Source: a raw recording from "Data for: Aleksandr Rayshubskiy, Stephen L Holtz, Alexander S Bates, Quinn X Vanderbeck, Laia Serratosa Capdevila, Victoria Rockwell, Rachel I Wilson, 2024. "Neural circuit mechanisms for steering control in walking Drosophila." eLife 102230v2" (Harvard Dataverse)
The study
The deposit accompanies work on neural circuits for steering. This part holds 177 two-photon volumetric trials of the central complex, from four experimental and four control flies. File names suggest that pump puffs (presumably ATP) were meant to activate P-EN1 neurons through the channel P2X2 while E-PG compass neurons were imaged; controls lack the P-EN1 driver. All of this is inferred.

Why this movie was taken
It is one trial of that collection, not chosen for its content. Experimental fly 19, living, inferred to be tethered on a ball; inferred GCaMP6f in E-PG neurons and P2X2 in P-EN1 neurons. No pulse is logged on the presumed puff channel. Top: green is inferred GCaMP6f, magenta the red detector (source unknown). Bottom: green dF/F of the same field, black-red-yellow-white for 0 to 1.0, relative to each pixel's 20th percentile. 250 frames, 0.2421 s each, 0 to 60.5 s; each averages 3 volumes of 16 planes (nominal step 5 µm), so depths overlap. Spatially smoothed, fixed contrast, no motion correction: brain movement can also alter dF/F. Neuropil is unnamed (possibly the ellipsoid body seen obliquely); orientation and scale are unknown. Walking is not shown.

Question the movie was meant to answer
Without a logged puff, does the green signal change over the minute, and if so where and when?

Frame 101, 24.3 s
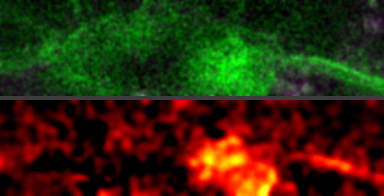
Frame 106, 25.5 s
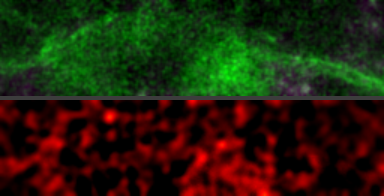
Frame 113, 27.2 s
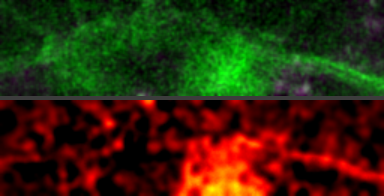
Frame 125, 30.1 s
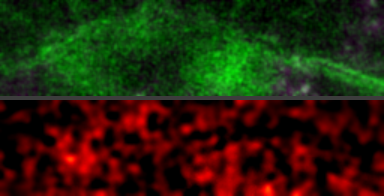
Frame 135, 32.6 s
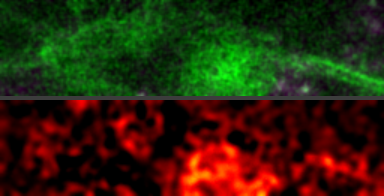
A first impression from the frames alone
E-PG activity rocks repeatedly between the lower corner and the middle of one limb, usually low first. Frames: activity is at the lower edge at 24.1, 31.1, 43.0, 46.7 and 51.8 s and in the middle of the limb at 24.3, 32.8, 48.4 and 53.5 s. The lower corner dims when the middle peaks (24.3, 29.2 and 60.5 s). The notes put the shift at about 15% of field height against outline motion under 1%. Inference: a bump may enter from the part of the ring below the field and swing back, or neighbouring E-PG groups may be recruited in sequence. A low-to-middle order that recurs without a logged puff is not explained by the background.

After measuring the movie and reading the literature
Fly compass activity shuffles between two neighbouring spots
In one recording of one fly, with no logged stimulus, activity in presumed compass neurons shifted back and forth between two neighbouring parts of a ring-like structure, as expected if the known heading signal wanders, though the fly's walking was not available to test this.

What cannot be tested comes first. Without walking data, depth-resolved planes and the ring below the field, neither the cause of this activity nor its true angle can be measured. Cell identity is inferred from the label.

What is seen, in one movie of one fly, is alternation within one limb of a ring-like neuropil. Between 23 and 60 s the brighter zone changes from the lower inner corner to the middle 8 times and back 7 times. The middle and the lower outer edge act together (r=0.92). The contrast is reliable, with a split-half r of 0.946. The zones are not exclusive, however: both are bright in 36 of 154 frames, including some that the first reader used as middle-only.

Could projection or averaging have made it? Each frame averages three volumes and overlaps sixteen planes. This can blur zones into each other and smooth a path, so it could create the continuous centroid, but averaging alone would not create sign-opposed changes. Selecting frames exaggerates alternation, so I counted all frames. Lateral motion gives an apparent signal of about 0.01 against 0.15-0.18 observed. Axial motion remains possible.

Amplitude change alone is not enough: one fixed pattern explains 0.495 of cross-validated variance along the axis, two explain 0.832, and a moving bump 0.841. The last two are not distinguishable. A small shift of one E-PG bump with changing amplitude is favoured mainly because it is known biology, at about 0.65; separate neighbouring groups are the main rival.

The low-first order is not established. Low was brighter before 10 of 10 rapid middle onsets, but this is partly a consequence of how onsets are chosen, and a time-shift control gives p=0.275. The cross-correlogram bias has p from 0.003 to 0.06 across regions, up to 0.143 with other settings, and 0.05-0.10 after motion regression; it is weak after 42 s.

None of five other movies shows the alternation. Two show a clear moving or pulsing patch: a control fly, as one unit (r=0.92), and fly 17 at puffs. One has a weak event, one is mostly motion, and the same fly's other trial has an incomparable field.

The nearest opened paper is the source itself, which says that the EPG bump 'often moves spontaneously'. Turner-Evans et al. report a broad E-PG bump that moves with turns in darkness, with drift and velocity-dependent amplitude. Movement without a puff is therefore expected, contrary to the first reader's claim, and nothing new is established.

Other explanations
1. Fixed neighbouring E-PG groups varying separately: 0.2. For: two-pattern fit 0.832, 36 of 154 frames with both bright. Against: nothing decisive at this resolution; a bump moving over such groups looks the same.
2. Axial brain motion or focus change: 0.1. For: no motion correction, 16 planes projected, left limb loses half its variance to motion regression. Against: low and mid keep 0.95 and 0.84 of theirs; vertical-motion pattern is a separate PC3 with 1.2%. Lateral motion is tested and too small; axial motion is not testable.
3. Directed low-to-middle sequence or one-way entry from below: 0.05. For: 10 of 10 onsets with low brighter, block-reversal p 0.003-0.06. Against: time-shift p=0.275, regression p=0.05-0.10, weak after 42 s; 7 exchanges go the other way.
4. Unlogged ATP leak: not testable; the control fly has logged puffs, so it does not decide this.

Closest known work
Nearest opened: PMC12279373 (source, passages). Same neurons, indicator and preparation; states that the EPG bump moves spontaneously and correlates with fly rotation. Differs: analyses puff-evoked jumps and returns in 45-degree sectors.
PMC5440168 (opened, passages): E-PG bump follows turns in darkness with some drift; about 100 degrees wide; amplitude varies with angular velocity. Same: movement between neighbouring sectors with amplitude change. Differs: behaviour recorded, ring resolved.
PMC10881393 (not opened, abstract opening only): EPG activity as heading angle; a lead.
Left as new: nothing established. A directional bias is the only part not covered, and it did not survive all tests.

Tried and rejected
Motion: full-field registration tracked mid-minus-low (0.58), but with the active limb masked it did not (-0.17). Red-channel difference 0.26: origin not settled, bleed-through possible. Return path round the ring: no rise in left limb or top after middle falls. Naive circular-shift null for order gave p=0 but destroys zero-lag structure, so it is not used. Onset count of 10 of 10 is rejected as proof because of selection; time-shift control p=0.275. In fly01 two estimates of the low lead differ: about 0.7 s between NMF components and 0.24 s between regions, with the zones rising together. Positive control: the same factorisation finds the visible puff-time patches in fly17_trial16, though low-first order is absent there (p=0.213).

